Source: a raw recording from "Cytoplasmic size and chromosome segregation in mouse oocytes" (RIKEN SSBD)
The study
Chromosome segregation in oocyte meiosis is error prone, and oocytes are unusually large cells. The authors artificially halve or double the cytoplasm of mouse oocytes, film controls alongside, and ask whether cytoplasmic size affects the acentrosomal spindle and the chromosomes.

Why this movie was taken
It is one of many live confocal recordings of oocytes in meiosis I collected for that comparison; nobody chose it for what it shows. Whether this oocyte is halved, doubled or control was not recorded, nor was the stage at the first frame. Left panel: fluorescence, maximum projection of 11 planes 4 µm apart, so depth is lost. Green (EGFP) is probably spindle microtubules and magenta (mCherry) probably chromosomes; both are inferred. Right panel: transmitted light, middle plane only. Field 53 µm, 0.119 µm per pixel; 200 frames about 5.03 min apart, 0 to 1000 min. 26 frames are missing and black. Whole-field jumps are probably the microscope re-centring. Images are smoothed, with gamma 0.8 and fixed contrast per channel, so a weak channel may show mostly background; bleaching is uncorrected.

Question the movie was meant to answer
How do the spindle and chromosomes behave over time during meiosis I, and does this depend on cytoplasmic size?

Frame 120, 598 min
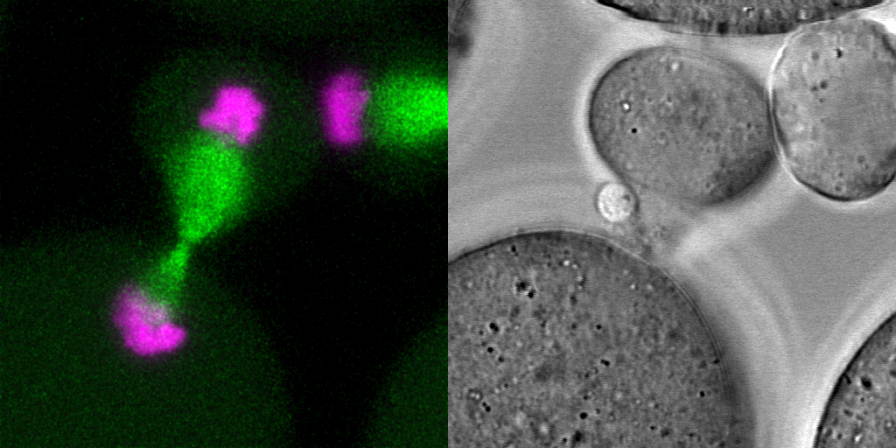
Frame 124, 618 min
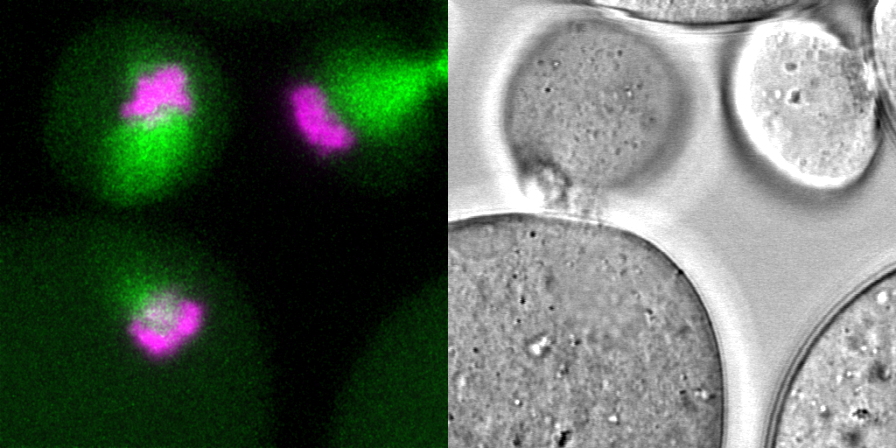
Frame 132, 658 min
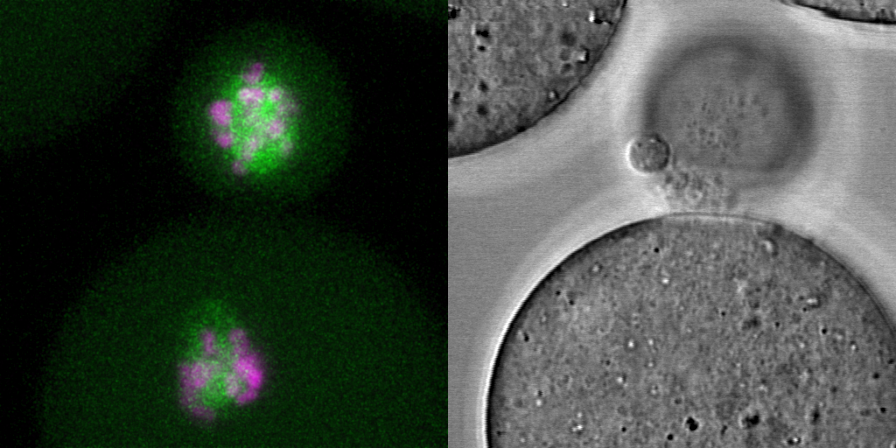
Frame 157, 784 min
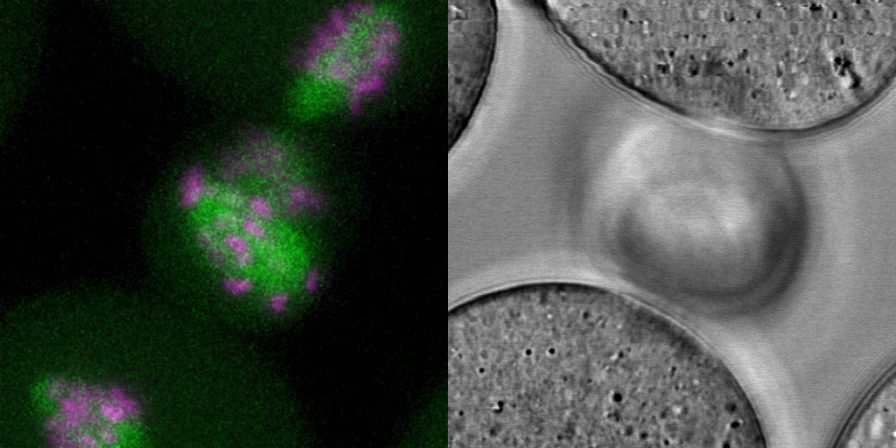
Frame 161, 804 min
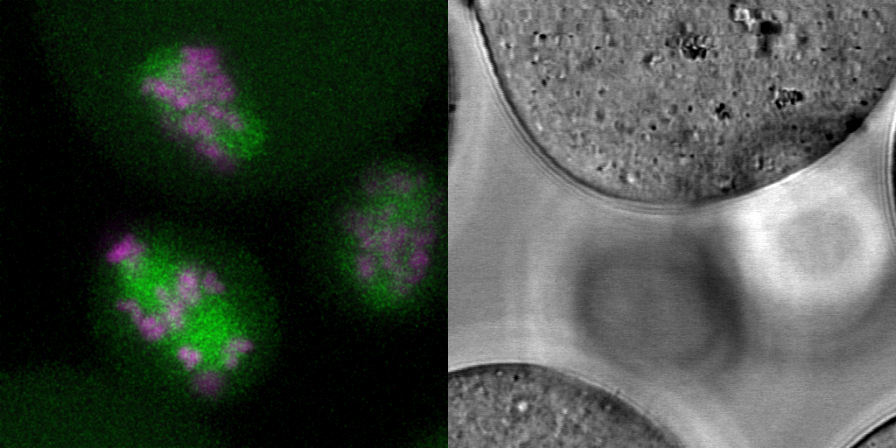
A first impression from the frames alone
Chromosomes leave their compact telophase form only around bridge loss, in both sister pairs. Seen: in the first pair the bridge breaks by 613 min, the oocyte's cup opens by 623 min and a two-ended spindle follows by 633-638 min. In the neighbour both sets are compact at 769 min while bridged, loosened by 779 min once the bridge is gone, and a spindle is two-ended by 789 min. Inference: bridge disassembly and meiosis II entry appear coupled despite very different clock times. A shared rise in CDK1 could dissolve PRC1 bundles and restart spindle assembly together, or the remaining midzone could hold tubulin and factors until it is released. Established knowledge: CDK1 rises again between meiosis I and II without S phase.

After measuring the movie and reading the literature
Chromosomes can loosen before the telophase bridge breaks
After the first meiotic division in four filmed mouse oocytes, the packed chromosomes loosened near the time the microtubule bridge to the polar body vanished, but in one cell clearly, and in a second depending on the cut-off used, they loosened before it broke, so the bridge need not go first.

The tests that would show coupling, cutting or stabilising the bridge and reading CDK1 activity, cannot be run on this archive. The test that can be run, timing both events in each oocyte, came out against the proposed order.

When meiosis I ends, a mouse oocyte and its polar body stay linked by a microtubule bundle while each chromosome set is a tight clump. Both sets then reopen and build a new spindle. The first reader proposed that clumps stay closed until the bridge goes.

In the first oocyte the description holds: bridge signal collapses at 604-614 min, the oocyte clump expands at 619-629 min and the polar body's at 634-644 min. Even here microtubule signal over the oocyte chromosomes rises by 599-604 min, before the bridge parts. The neighbour is weaker: its oocyte set is cut by the image edge at 769 min and looks already open around microtubules.

The other three movies decide it. In L39 chromosomes spread at 491-501 min with the bridge still 5.4-5.6 um wide; it goes at 512-517 min. This order survives every cut-off from 10 to 40% expansion. In L17 loosening leads at three of four cut-offs and ties at the strictest. In L33 the sign changes with the cut-off. So bridge-first is clear in 1 of 4 oocytes. No complete two-ended spindle with an intact bridge was seen, which would have been the strongest refutation.

Proximity itself is real: 4 of 4 oocytes have the events within about 40 min. Different anaphase times explain the different clock times: bridge half-loss comes about 76-83 min after anaphase onset in three oocytes, and 83-109 min in L39, where missing frames widen the estimate. Two events following the same trigger coincide without either controlling the other. That is inference; cause is untested. Known biology suffices: Cdk1 is rapidly reactivated after meiosis I exit.

Could the data handling create this? Projection of planes 4 um apart can make a tilted cup look spread, which may explain L17's early rise but not L39, where both sets open with microtubules between the chromosomes. Saturated green hides early bridge thinning, so bridge decline may start before it is measured; width does not change in L39 until 507 min. Five-minute sampling and black frames limit offsets to about 5-10 min.

The source abstract does not discuss this stage; the full paper was unavailable. PMC10654508 already shows telophase I to metaphase II live, with midbody arms persisting at metaphase II. The proximity is ordinary; the dependence is not supported. Only the cell-to-cell spread in order is left, and four cells of unknown treatment cannot establish it.

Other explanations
1. Midzone must first release tubulin or factors. For: main movie order. Against: L39 at every cut-off, L17 at three of four. As a strict requirement contradicted in at least 1 of 4 cells; partial competition for tubulin is not excluded. About 5%.

2. A tight shared CDK1 switch acting on both. Needs a CDK1 reporter or perturbation: cannot be run here. For: both events fall within about 40 min of each other in 4 of 4, and the spread of offsets shrinks from about 50 min (20% cut-off) to about 30-36 min (30-40%). Against: the sign of the offset still differs between cells. About 12%; a loose version merges with the best explanation.

3. Projection or rotation making a tilted cup look spread. Could produce the early Rg rise in L17 (595-605 min) and part of L33. Unlikely for L39, where both sets open progressively and microtubules fill between the chromosomes. About 3% as the whole explanation.

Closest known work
Nearest, PMC10654508 (opened): live mouse oocytes with MKLP1-GFP and SiR-tubulin from anaphase I through late telophase I (02:20) to the metaphase II spindle (03:00). It finds midbody arms persisting at metaphase II and suggests abscission after the MII spindle forms. Same transition, and it already argues against abscission as a prerequisite. Left over: per-oocyte lag between chromosome loosening and loss of the thick bridge, not in the passages read; four cells here are too few to make that a finding. Note that membrane abscission is not what is measured here.

PMC4418673 (opened): Cdk1 rapidly reactivated after MI exit; no bridge timing in the passages read.
PMC6168559 (opened): 5-min imaging of anaphase I to dense clusters, about 25 min; covers the stage before.
PMC2556383 (opened): live GFP-tubulin and RFP-histone through polar body extrusion; cyclin B1 re-accumulates; no lag in the passages read.
PMC7253481 (opened): PRC1 at the anaphase I midzone and on the MII spindle; no timing link in the passages read.

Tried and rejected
Neighbour pair as a second clean example: oocyte set cropped at the key frame. Polar body at the right edge in frames 119-129, bridged and compact, leaves the field; whether it belongs to the 764-789 min pair is unknown, so no long-bridge claim. L17 polar body Rg: dim and out of focus. My earlier idea that loosening varies 50-95 min while bridge loss is constant: it depends on the 20% cut-off and is largely lost at 30-40%, so lowered. Treatment groups unknown, so no size comparison. Not run: laser cutting or stabilising the bridge, CDK1 reporter (impossible on archived data), and 3D spread (only projections supplied).

